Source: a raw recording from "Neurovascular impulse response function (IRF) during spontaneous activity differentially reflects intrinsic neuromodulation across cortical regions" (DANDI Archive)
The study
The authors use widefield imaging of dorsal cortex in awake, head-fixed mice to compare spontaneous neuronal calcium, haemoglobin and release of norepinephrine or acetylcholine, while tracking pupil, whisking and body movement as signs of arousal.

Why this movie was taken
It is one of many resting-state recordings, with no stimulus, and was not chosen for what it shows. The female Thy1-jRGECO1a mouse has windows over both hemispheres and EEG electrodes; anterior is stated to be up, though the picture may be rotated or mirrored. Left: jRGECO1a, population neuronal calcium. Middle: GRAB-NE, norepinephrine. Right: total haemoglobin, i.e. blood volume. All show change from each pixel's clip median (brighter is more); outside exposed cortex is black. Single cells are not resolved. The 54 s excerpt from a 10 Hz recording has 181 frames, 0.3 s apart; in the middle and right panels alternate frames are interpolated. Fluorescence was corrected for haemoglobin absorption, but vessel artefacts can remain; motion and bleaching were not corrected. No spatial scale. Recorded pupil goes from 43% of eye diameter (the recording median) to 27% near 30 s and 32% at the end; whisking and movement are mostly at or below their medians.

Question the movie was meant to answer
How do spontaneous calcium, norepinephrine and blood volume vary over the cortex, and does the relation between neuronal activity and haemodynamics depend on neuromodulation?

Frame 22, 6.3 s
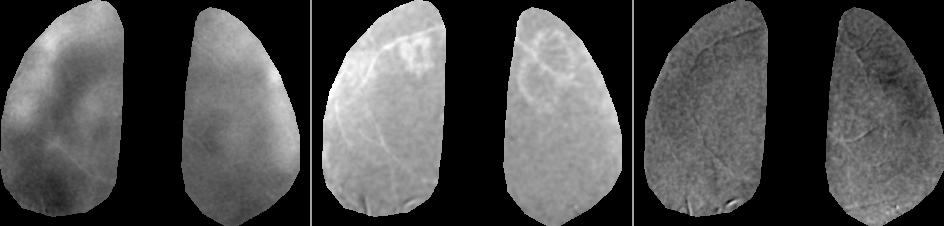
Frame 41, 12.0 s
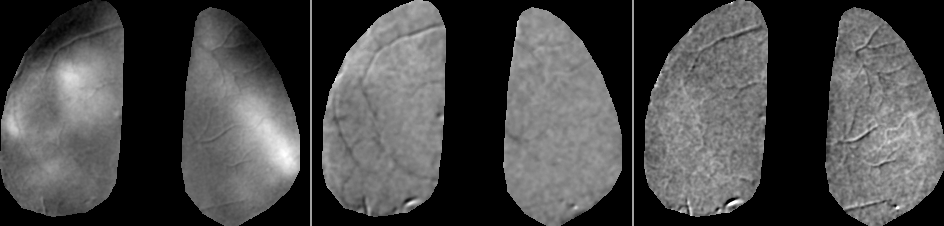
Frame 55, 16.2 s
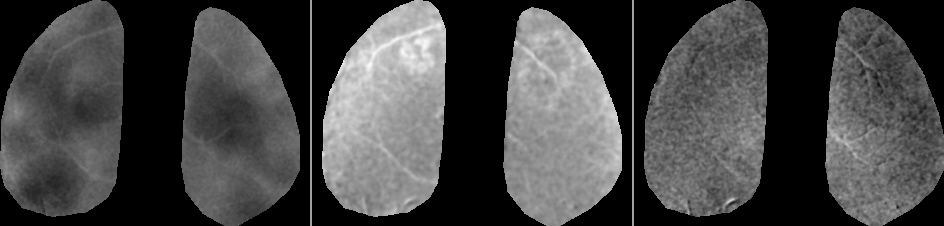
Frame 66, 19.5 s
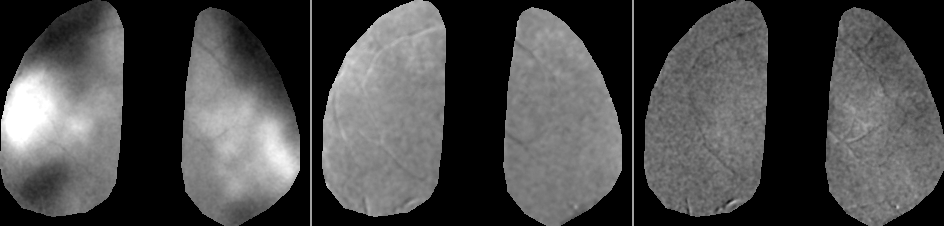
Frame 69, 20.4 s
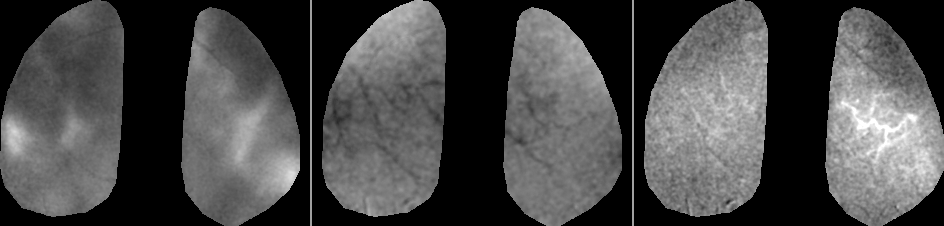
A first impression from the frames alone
A fixed frontolateral calcium hotspot re-ignites at almost the same point many times, sometimes almost alone. Seen: a small round focus returns to nearly the same point at 6.0, 9.0, 10.8, 21.6, 24.6, 25.5, 32.4, 45.0, 47.1 and 52.2 s, often with a mirrored partner. At 32.4 s the pair is almost the only activity in otherwise quiet cortex. At 27.6 s a different focus, just lateral and anterior, lights up while the usual site is a dark spot, so the site can be silent while its neighbours are active. The notes treat these foci as part of a slow-wave cycle. A fixed, column-like, bilateral locus instead suggests a callosally coupled pacemaker-like site, or a motor field (orofacial or whisker) active before or with tiny movements. Some events (9.0, 25.5, 45.0 s) coincide with paired vessel edges that indicate motion; others (6.0, 10.8 s) do not. A large vessel runs beside the site in one hemisphere, so an optical contribution must be excluded. The mirrored partner argues against that as the full cause.

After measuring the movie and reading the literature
A tiny mirrored frontal spot repeatedly lights up
In two mice (three recordings), one spot about half a millimetre wide in the side-front cortex of each hemisphere flashes again and again at nearly the same place, usually on both sides together.

What could not be tested comes first: no atlas, jaw video, EEG trace, expression map or silencing was available, and the one pacemaker test possible was negative.

In a quietly resting mouse, one small spot in the front-lateral cortex of each hemisphere flashes repeatedly. The first reader saw this correctly and undercounted it. The foci are the two most locally variable points of the field whichever of three filter scales is used. Their 25 strongest flashes scatter by 1.3-1.5 px, against 4-8 px elsewhere. Twenty-one joint events occur in 54 s. In 4 of 21 the pair holds most of the strongly active pixels; usually other cortex is active too. At 27.6 s both foci are dark while a neighbour is bright.

The pair repeats in 3 of 3 bilateral recordings from two mice, with nearly the same separation. It is clearest in the two sessions of one mouse. In the second mouse the left focus is less fixed (5.0 px) and loses first place with the finest filter. Two one-hemisphere mice show a weaker anterolateral focus of unproven homology.

Motion is an unlikely cause: events are not tied to edge signal measured away from the foci, and the pair stay top in the calmer half of all three movies. Local blood volume rises about 0.6-1.2 s after calcium, as neuronal activity predicts, though not more than elsewhere at every focus. Uneven indicator expression could amplify the spot and would be shared within a mouse line. Gain alone should not let it go dark beside bright neighbours, which happens in all three movies, nor follow its surround so loosely.

The stronger claims fail or stay open. Left-right coupling is high (0.82), but many sites match it. No lead over other anterior cortex is seen; faster leads are invisible at 0.3 s. Whisking, movement and pupil relate weakly.

My reading, by inference, is a functional module in anterolateral sensorimotor cortex. Its laterality (about 2.65 mm) fits jaw motor cortex (2.4-2.6 mm), but it seems about 1 mm too posterior, so forelimb or mouth cortex remains possible.

The record mentions no such site; the paper could not be found. Spontaneous bilateral motifs matching body maps are known (PMC7026117). What is left as new is this pair's position, fixity and occasional independence, in two mice. Classic module-mapping papers were not opened and may contain it.

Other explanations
(1) Motion or vessel artefact, <5%. A motion index measured away from the foci is no higher at events than after circular shifts (p 0.16, 0.84, 0.34 in the three movies), and the pair remain the top two points in the low-motion half of all three. Against: by the whole-field index only 10/21, 6/20 and 2/12 events fall in the low-motion half. The index is indirect and the movie was not motion-corrected.
(2) Uneven indicator expression (local gain), ~20% as main cause. Thy1-jRGECO1a is mosaic and its pattern is conserved across mice of a line, so repetition does not exclude it. Against pure gain: core-annulus r 0.72-0.83, field median 0.92-0.94, and dark-with-bright-neighbour frames in 3 of 3 movies. Gain on top of a real module remains possible.
(3) Pacemaker, ~5%: correlation of the pair with the rest of anterior cortex is within +/-0.14 at every lag from -0.9 to +0.9 s; event-triggered maps show no consistent lead. Leads under 0.3 s are untestable.
(4) Unrecorded mouth or face movement drives it, ~35% (compatible with the main reading): 2-s whisking, accelerometer and pupil bins relate weakly and inconsistently (|rho| up to 0.39).
(5) Drowsiness-specific slow wave, ~20%: it also occurs in session 2, whose pupil and whisking rise late in the clip; EEG not available.
(6) Special callosal coupling: not needed; many sites are as well coupled.

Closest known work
Nearest: PMC7026117 (opened, passages): spontaneous motifs matching limb or whisker sensory maps, also in quiet wakefulness, stated to be bilateral. Same: fixed-area, bilateral spontaneous events. Differs: voltage dye, sensory-template areas, no frontolateral spot. Left as new: the position, tight scatter, near-solitary events and independent silence of this pair. 
PMC6510533 (opened, passages): ongoing activity is largely bilateral, less so laterally; area averages, no hotspot. It cites Mohajerani 2010/2013 and Vanni 2014/2017 on mirrored activity and modules, which I did not open and which may already contain this. 
PMC6859494 (opened, passages): compact tongue-jaw areas; evoked, not spontaneous; more anterior. 
PMC8285666 (opened, passages): orofacial cortex suppressed separately from whisker cortex, in a task. 
PMC11136495 (opened, passages): spontaneous activity and face/body movement, cellular imaging; no mirrored hotspot in passages read. 
PMC6181368 (opened, passages): indicator expression, relevant to the gain rival.

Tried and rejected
Adverse and null results: Thy1_335 left scatter is 5.0 px, no tighter than several other loci there, and with the 2-6 px filter its top variance point is (15,136), not a focus. Near-solitary events are a minority (13 of 53 joint events). Bilateral coupling is not exceptional. No pacemaker lead, no dominant rhythm, weak behaviour relation. HbT coupling is not unusual for the field at every focus: 0.37 (L, Thy1_335) is below the 95th percentile of 0.41 and 0.45 (L, main) barely above 0.44. GRAB at the main left focus falls to r = -0.52 after calcium but not on the right; signs differ between sides and movies, and haemoglobin residue is likely, so no norepinephrine claim. K-means puts the focus inside a larger anterolateral parcel in Thy1_332 and in its own small bilateral parcel only in Thy1_335, so a separate area is not established. The first panel alignment was wrong; its GRAB/HbT lags are discarded and redone. The last two searches were refused, quota spent.
Processing: wide-field fluorescence is a depth-summed, scattered signal, so the 0.5 mm width is an upper-limit-like blur, not cell clusters. Median subtraction cannot create a mirrored, time-varying spot; band-pass sharpens it but the unfiltered residual shows it. Choosing the variance maximum guarantees a winner, so the evidence is the mirrored match and its repetition. The 54 s excerpts are about 9% of each recording and 0.3 s sampling aliases anything above 1.67 Hz; event rates should not be generalised.

